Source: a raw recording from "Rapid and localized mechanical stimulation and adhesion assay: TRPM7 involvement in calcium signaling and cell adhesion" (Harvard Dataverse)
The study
The authors vibrate the gel beside human umbilical vein endothelial cells (HUVECs) with a glass probe and record intracellular calcium. One series varies the gel coating; the other compares siRNA against the ion channel TRPM7 with non-targeting siRNA.

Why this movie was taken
It is one of many single-field recordings, not selected for what it shows, in the non-targeting siRNA control group (siRNA given 2 days earlier). The gel is fibronectin-coated polyacrylamide, about 20 kPa, at 37 C. Left: DIC. Right: same field, YPet/ECFP ratio of the Cameleon FRET sensor (higher = more calcium), log colour scale: blue <=1.5, cyan 2.0, green 2.7, yellow 3.7, red >=5. Brightness follows sensor fluorescence; colour in dim areas is unreliable. 40x widefield; pixel size not recorded (about 0.4 µm, inferred). There are 27 unevenly spaced frames over 0-693 s: frames 1-6 every 30 s to 150 s, frames 7-14 every 5-8 s from 259 to 303 s, then every 30 s. The stimulus (about 207 Hz, probe about 6 µm from the cell edge) falls in the unfilmed gap between frames 6 and 7; probe position is not logged. Fluorescence is smoothed and background-subtracted, without bleach or drift correction.

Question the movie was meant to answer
Does the calcium ratio in this control cell differ before and after the probe vibration, and if so, when and where?

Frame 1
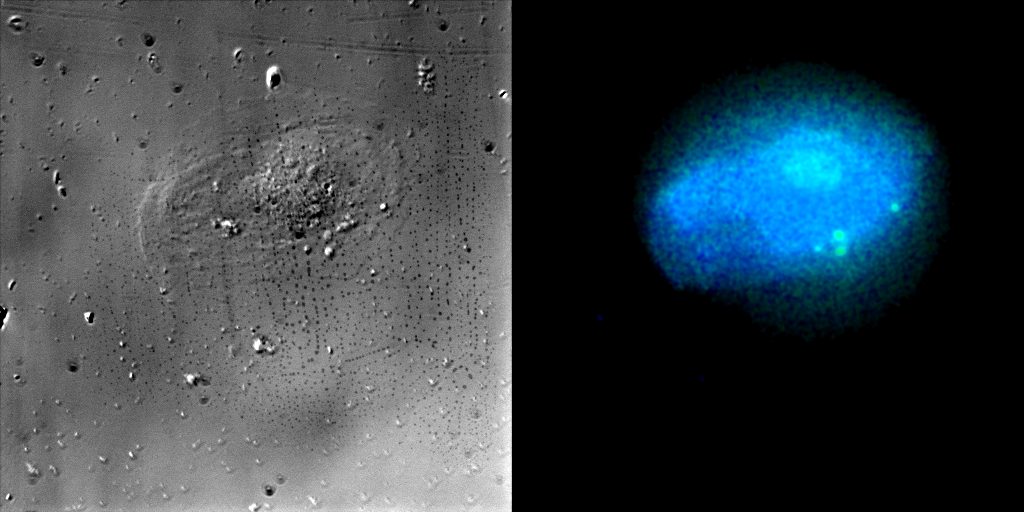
This is a single, well-spread human umbilical vein endothelial cell anchored to a fibronectin-coated gel, presumably through integrin adhesions. In DIC, its organelle-rich centre is granular, and a thin lamella with curved ridges extends to one side. In endothelial cells generally, pumps keep cytosolic calcium near 100 nM against a steep gradient from outside the cell and from the ER. Opening plasma-membrane channels, or IP3 receptors on the ER, lets calcium in. Calcium binding to Cameleon's calmodulin brings ECFP and YPet into closer coupling, raising the ratio. Vibrating the gel should pull on the cell's adhesions and cytoskeleton and could open mechanosensitive channels. TRPM7 is the candidate here, and the non-targeting siRNA should leave it expressed.

Before the stimulus, the cell looks quiet: most of the well-lit cytoplasm reads about 1.7-1.9, with no hot edge or wave, although one frame cannot exclude slow oscillation. The ratio is slightly higher, about 1.9, over the thick cell centre, which may reflect the nucleus or local sensor and background differences as much as calcium. A few small spots, about 2.0-2.3, coincide with refractile granules in DIC, so they are probably autofluorescent or sensor-accumulating bodies rather than calcium microdomains. The dim rim cannot be interpreted reliably.

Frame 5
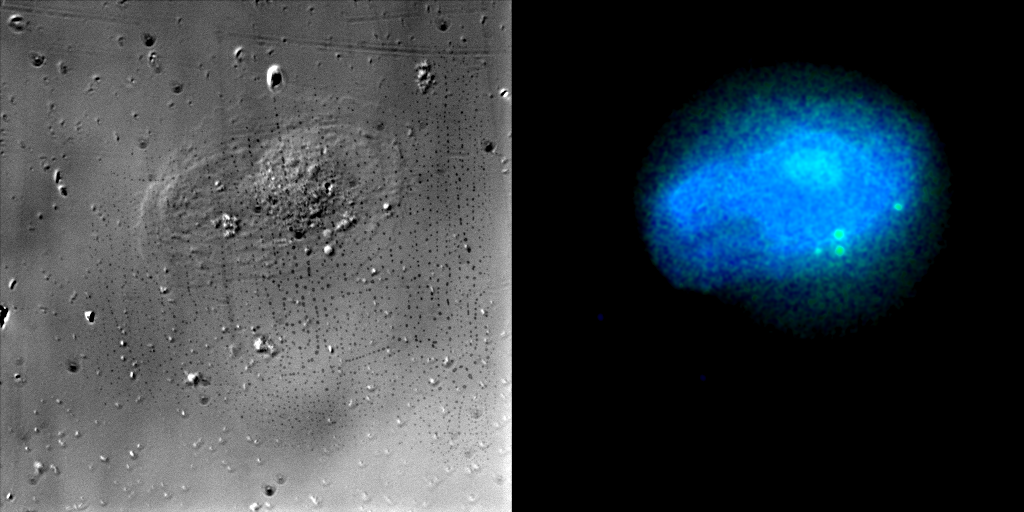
The unstimulated cell keeps its cytosolic calcium at a steady resting level: across five frames spanning about two minutes at the stated 30 s spacing, most of the well-lit cytoplasm stays between about 1.5 and 2, with no wave or local rise. Presumably, leak into the cytosol is being balanced by the plasma-membrane and ER pumps. This weakens the possibility of a large, slow oscillation, although a spike lasting only seconds could fall between frames. The cytoplasm may read very slightly lower by the end, but the shift is close to frame-to-frame flicker, and uncorrected bleaching of YPet could produce it.

The higher central oval persists in the same place, which fits a fixed nuclear or thickness-related sensor difference better than a calcium transient. The small spots also persist, unlike brief calcium puffs, supporting the granule interpretation. In DIC the lamella and cell outline hold, so adhesion appears stable. This is a usable baseline for the vibration.

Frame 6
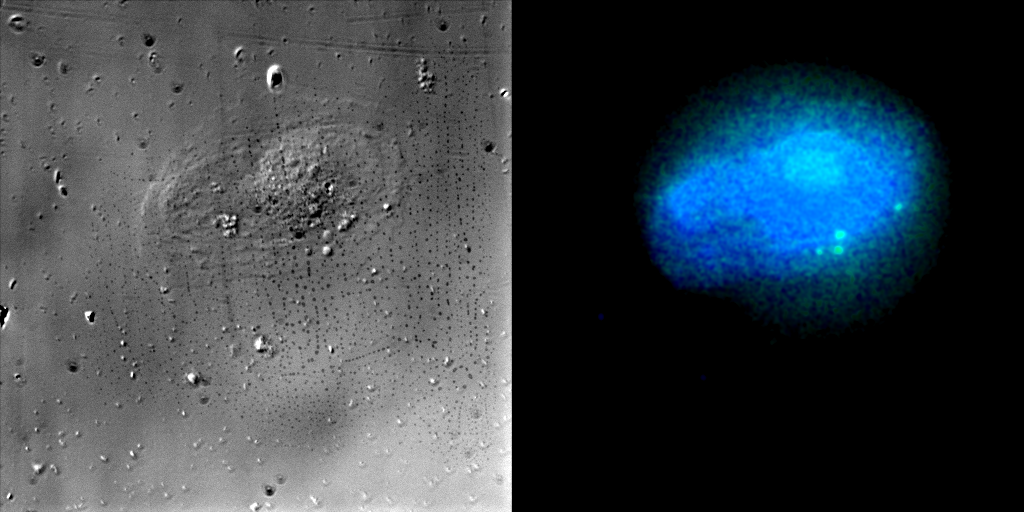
The cell is still holding resting calcium. Most of the well-lit cytoplasm stays near 1.7-1.8, the lamella and the region around the nucleus keep their earlier pattern, and no wave or hot edge appears. The central oval is unchanged at about 1.9, so nothing suggests calcium release.

The bright bodies near the cell margin read slightly lower, and two neighbours seem to shift in opposite directions by only about a pixel. If real, that would suit small vesicles or lysosome-like bodies jostling in the cytoplasm, though focus change or noise could produce it too. In DIC the outline and lamella hold, so adhesion looks stable.

This is the sixth frame, about 150 s by the stated schedule, and so the last view before the vibration. It completes a flat baseline, although the unfilmed gap that follows could hide both the onset and the peak of a fast response.

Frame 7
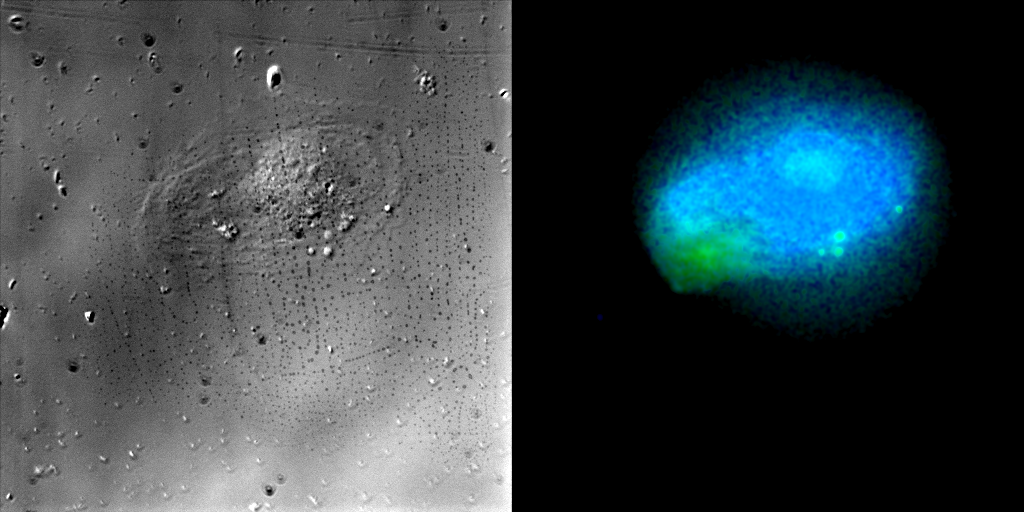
The cell now carries a local rise in calcium. This is the first view after the vibration (frame 7, about 259 s by the stated schedule). One corner of the lamella, away from the granular centre, has gone from about 1.7 to about 2.5. The ratio grades through about 2 into the neighbouring cytoplasm, while the far side of the cell stays within a few hundredths of rest. The corner rise far exceeds the baseline flicker.

An edge-weighted gradient suits calcium entering through plasma-membrane channels, perhaps stretch-gated ones such as TRPM7, with buffers and pumps limiting its spread. In earlier work with a similar device, about 20% of untreated HUVECs responded only locally, and emptying the ER or blocking PLC made local responses the majority (PMC3203865); this cell may therefore have had entry without much ER amplification. Local ER release, or a small membrane leak caused by the probe, could look similar. Two large debris clumps and several small particles on the gel just beyond this corner have gone or moved, while the rest of the gel surface is little changed, so the probe probably worked on this side.

The lamella remains attached in DIC. A granule cluster within its outline looks different, but it was changing before the stimulus too. The patch is fairly dim, so its exact ratio is uncertain, and onset and peak were not filmed.

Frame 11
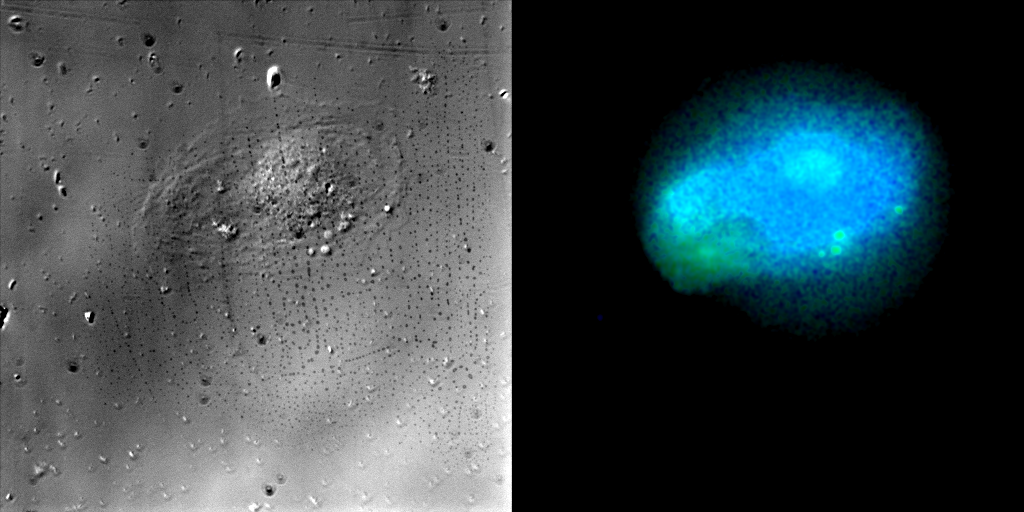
The cell is now pulling its local calcium rise back down. Over these five frames, roughly 25 s by the stated schedule (to about 284 s), the lamella corner falls from about 2.5 to about 2.2, mostly in the first two intervals and then more slowly. The neighbouring lamella rises from about 1.86 to 1.95 as the corner declines, then holds. This order suggests that entry or release has slowed while calcium diffuses inward against buffering and pumping, presumably by PMCA at the membrane and SERCA on the ER. The central oval and the far cell body creep up by only about 0.03, which could be a trace of spreading calcium or sensor drift. No regenerative wave crosses the cell, which weakens the case for widespread IP3-receptor release but cannot identify the source.

The corner stays dim, with an arc-shaped inner border, so thinned cytoplasm, lost sensor or background error may contribute to its ratio. The outline and lamella hold in DIC, so there is no visible retraction. Partial recovery argues against a large, unsealed membrane tear, though a small resealing leak remains possible: laser wounds in HUVECs reseal within about 30 s (PMC10161044).

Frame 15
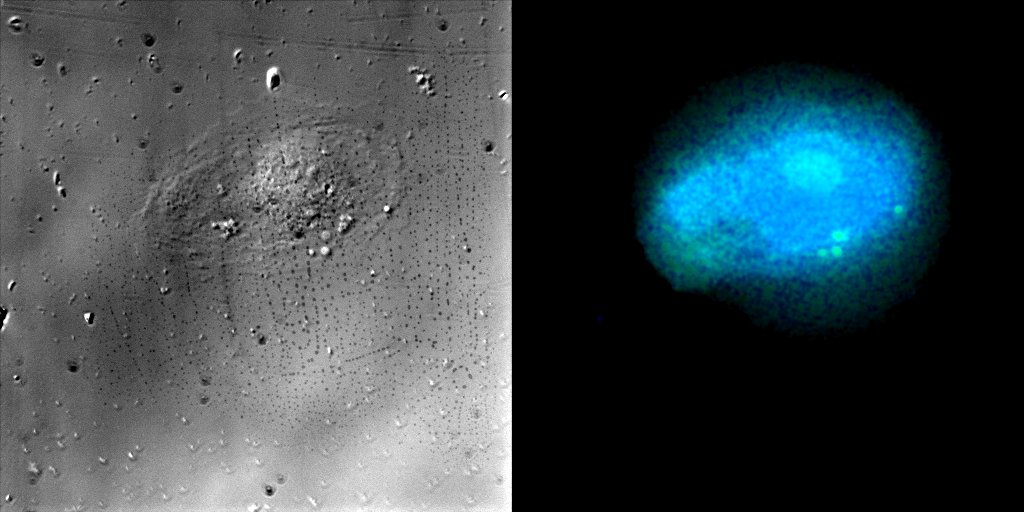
The cell keeps clearing its local calcium rise, but slowly. Over roughly 50 s (about 284 to 333 s by the stated schedule), the lamella corner eases from about 2.2 to about 2.0. Most of that fall comes in the first 20 s and the last 30 s add little, so clearance is slowing as the gradient shrinks. About a third of the rise seen in the first view after vibration is left. The neighbouring lamella, which had held near 1.94, slips to about 1.87, while the central oval barely changes. Both regions falling together fits net removal from the cytosol, presumably by PMCA and SERCA, more than simple spreading into the cell, although the far cell body sits about 0.04 above rest, which may be a little spread calcium. The slow tail could mean that a little entry or leak still offsets the pumps.

The corner remains dim behind its arc-shaped border even as its ratio falls, so a fixed background error alone cannot explain the rise. The lamella stays attached in DIC, and its margin just beside the corner may have begun to creep outward, by about 1 µm at most. The granule cluster there looks altered, but so does a similar clump outside the cell, so this is probably loose debris or focus rather than organelles responding.

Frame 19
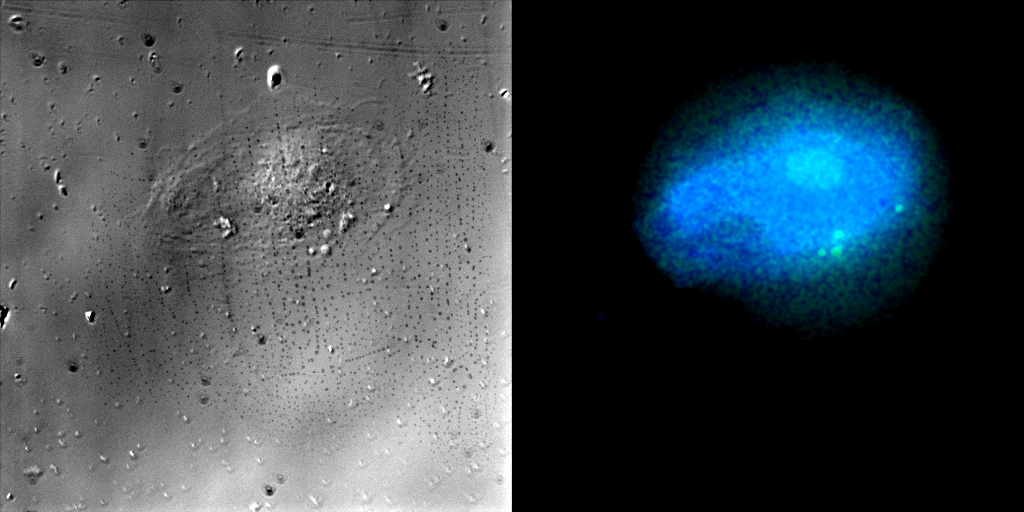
The cell has now cleared its local calcium rise. Over about two minutes (about 333 to 453 s by the stated schedule), the lamella corner falls from about 2.0 to about 1.74, back to its pre-vibration level. The neighbouring lamella falls alongside it, from about 1.87 to 1.76, and the small excess over the cell body, about 0.04, also fades. The lost calcium therefore did not accumulate in the rest of the cell, which fits export by PMCA and uptake by SERCA.

Only about a seventh of the rise seen just after vibration remained by 393 s. The slow tail could track a dwindling entry or leak, or calcium coming back off buffers and the sensor as the pumps work. Full reversal argues against lasting membrane damage, but fits both channel closure and resealing.

As calcium recovers, the stimulated corner begins to change shape. Its lower margin draws in by roughly 2 µm and the sensor signal in the corner weakens by more than a tenth, while the margin just beside it pushes out by about 1 µm. The cell outline elsewhere holds. This is probably the start of local lamella retraction with a new protrusion next to it; calcium-activated myosin contraction is one possible cause, since local calcium pulses drive lamella retraction through myosin light chain kinase in migrating cells (PMC4421034).

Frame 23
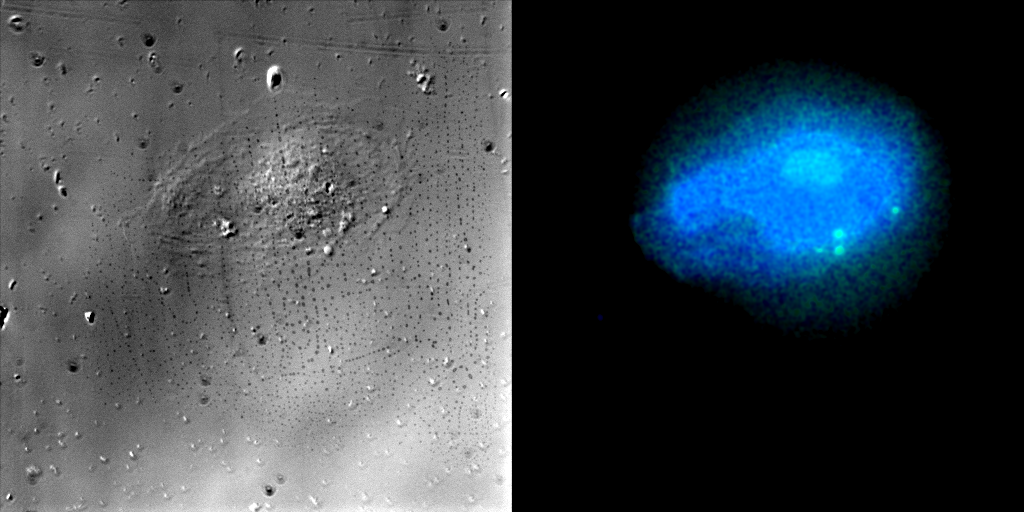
The cell stays at resting calcium but is reshaping the corner that responded. Over about two minutes (about 453 to 573 s by the stated schedule), the corner and the adjoining lamella remain at about 1.7-1.75, with no second rise, wave or oscillation. Pumping and leak therefore appear balanced again, and whatever pathway the vibration opened shows no sign of remaining active. The cell body drifts marginally lower, close to flicker, which could be YPet bleaching. The central oval persists after the response has ended, again favouring a fixed nuclear or thickness difference.

The corner's margin keeps retracting, by another 1-2 µm, and its sensor signal dims further, far more than elsewhere in the cell. Just beside it the cell puts out a pointed projection about 2 µm farther, visible in both DIC and the sensor outline. Retraction and protrusion side by side suggest active actomyosin and actin remodelling rather than drift, since the opposite margins stay in place. Whether the earlier calcium rise set this off is a guess.

The peripheral high-ratio spot moves slightly inward along with its refractile granule in DIC, while one of the other spots fades as its granule becomes harder to see. This paired behaviour strengthens the granule interpretation over calcium microdomains; vesicle movement or a change of focus could explain it.

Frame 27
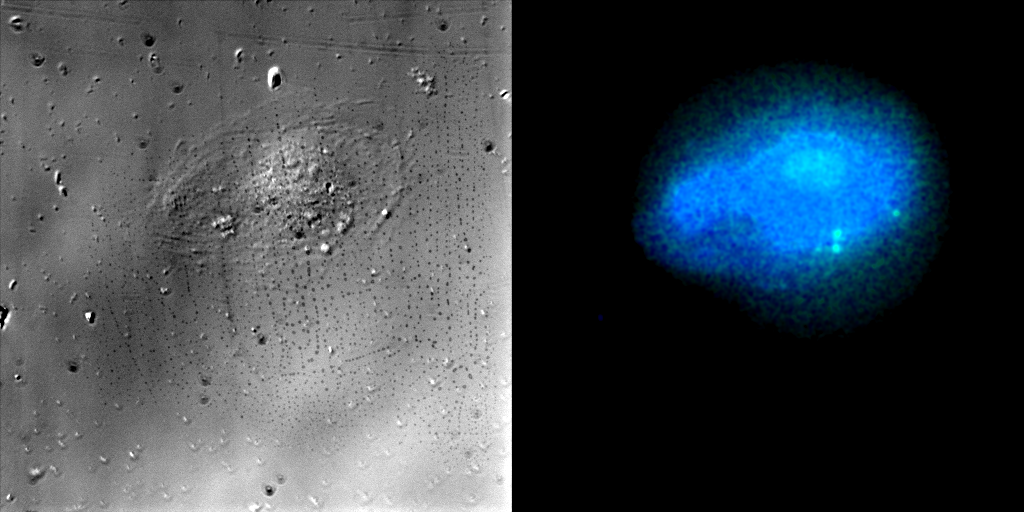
The cell stays at resting calcium to the end of the recording while its stimulated corner goes on retracting. Over the last two minutes (about 573 to 693 s by the stated schedule), what remains of the corner and the adjoining lamella stays at about 1.7-1.75 and the central oval at about 1.9, with no second rise or wave. Four minutes of quiet since recovery suggest that leak and pumping are balanced again, without delayed oscillations, although spikes of a few seconds could be missed.

The corner's margin withdraws by up to another 2 µm. It now lies roughly 5 µm inside its pre-vibration position, leaving outside the cell a granule on the gel that had marked its edge. The neighbouring projection stops advancing and still stands about 4 µm beyond the old margin. Most of the cell outline has not moved, so the cell as a whole stays spread. Retraction that continues with calcium at rest cannot need ongoing calcium elevation; it may be myosin or adhesion changes outlasting the signal, damage to local adhesions by the vibration, or ordinary migration. The granule-associated spots wax and wane slightly, like their granules in DIC, so movement or focus explains them better than calcium.

The ratio therefore did differ after vibration: locally, in one lamella corner, already raised at about 259 s and back to baseline by about 453 s. Slowly closing channels or a resealing membrane leak could both explain this, and a single control cell cannot show whether TRPM7 was responsible.

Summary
A spread HUVEC keeps cytosolic calcium low by balancing leak with pumping, presumably by PMCA at the membrane and SERCA on the ER. From 0 to 150 s by the stated schedule, it held a resting ratio of about 1.7-1.9, highest over the central oval. In the first view after vibration (259 s), one lamella corner read about 2.5, with a gradient into its surroundings. The corner eased to about 2.2 by 284 s while the adjoining lamella rose to about 1.95, so calcium probably spread inward as it was buffered and removed. Both regions then declined to about 1.75 by 453 s; the far cell body rose by only about 0.05 at most. No wave crossed the cell in any frame, and calcium stayed at rest to 693 s. From about 350 s onward the same corner retracted, ending roughly 5 µm inside its old margin, while a pointed projection grew beside it; the rest of the cell stayed spread. Entry through mechanosensitive channels, local ER release or a resealing membrane leak could each have caused the rise. The full reversal of calcium argues only against lasting membrane damage.

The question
Yes, the ratio differs, but locally and transiently. The stimulated lamella corner stays near 1.7-1.75 in frames 1-6 (0-150 s), reads about 2.5 in frame 7 (259 s), and is still about 2.2 in frame 11 (284 s; labelled 267 s). About a third of the rise remains at 333 s; it is back to baseline by frame 19 (453 s; labelled 480 s) and stays there to frame 27 (693 s). The movie clearly answers whether a difference exists and where. It only partly answers when, because onset and true peak fall in the unfilmed gap and the corner is dim. Probe position is not logged, though debris was swept from the gel just beyond this corner. Vibration as the cause rests on that and on timing, and one control cell cannot implicate TRPM7.

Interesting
1. The rise is strongest in a dim zone whose arc-shaped border already existed at rest. Thin cytoplasm has more membrane per volume, so modest entry could raise calcium more there. The location is fairly certain, the explanation a guess. Thickness imaging with a log of probe position, or vibrating a different edge, would test it.

2. The response stayed local, which about 20% of untreated HUVECs did in earlier work, and which became the majority when ER stores were emptied or PLC was blocked (PMC3203865). Other controls in this dataset range from a similar local rise to a cell-wide one. Perhaps entry here was too small to trigger ER release. The corner took about three minutes to recover, and another locally responding control took about as long, so slowness alone does not prove continued entry. Removing external calcium or adding a TRPM7 blocker soon after vibration would test entry; a membrane-impermeant dye would reveal leak, and thapsigargin would test release.

3. The corner that took up calcium retracted afterwards, mostly once calcium was falling or back at rest, and a protrusion formed next to it. I am confident of the shape change, since the other margins held, but not of its cause: calcium-driven myosin contraction, adhesions loosened by the vibration and ordinary migration are all possible, and another locally responding control did not visibly retract at its responding edge. An actin or adhesion reporter, sham-stimulated cells and myosin inhibition would test it.

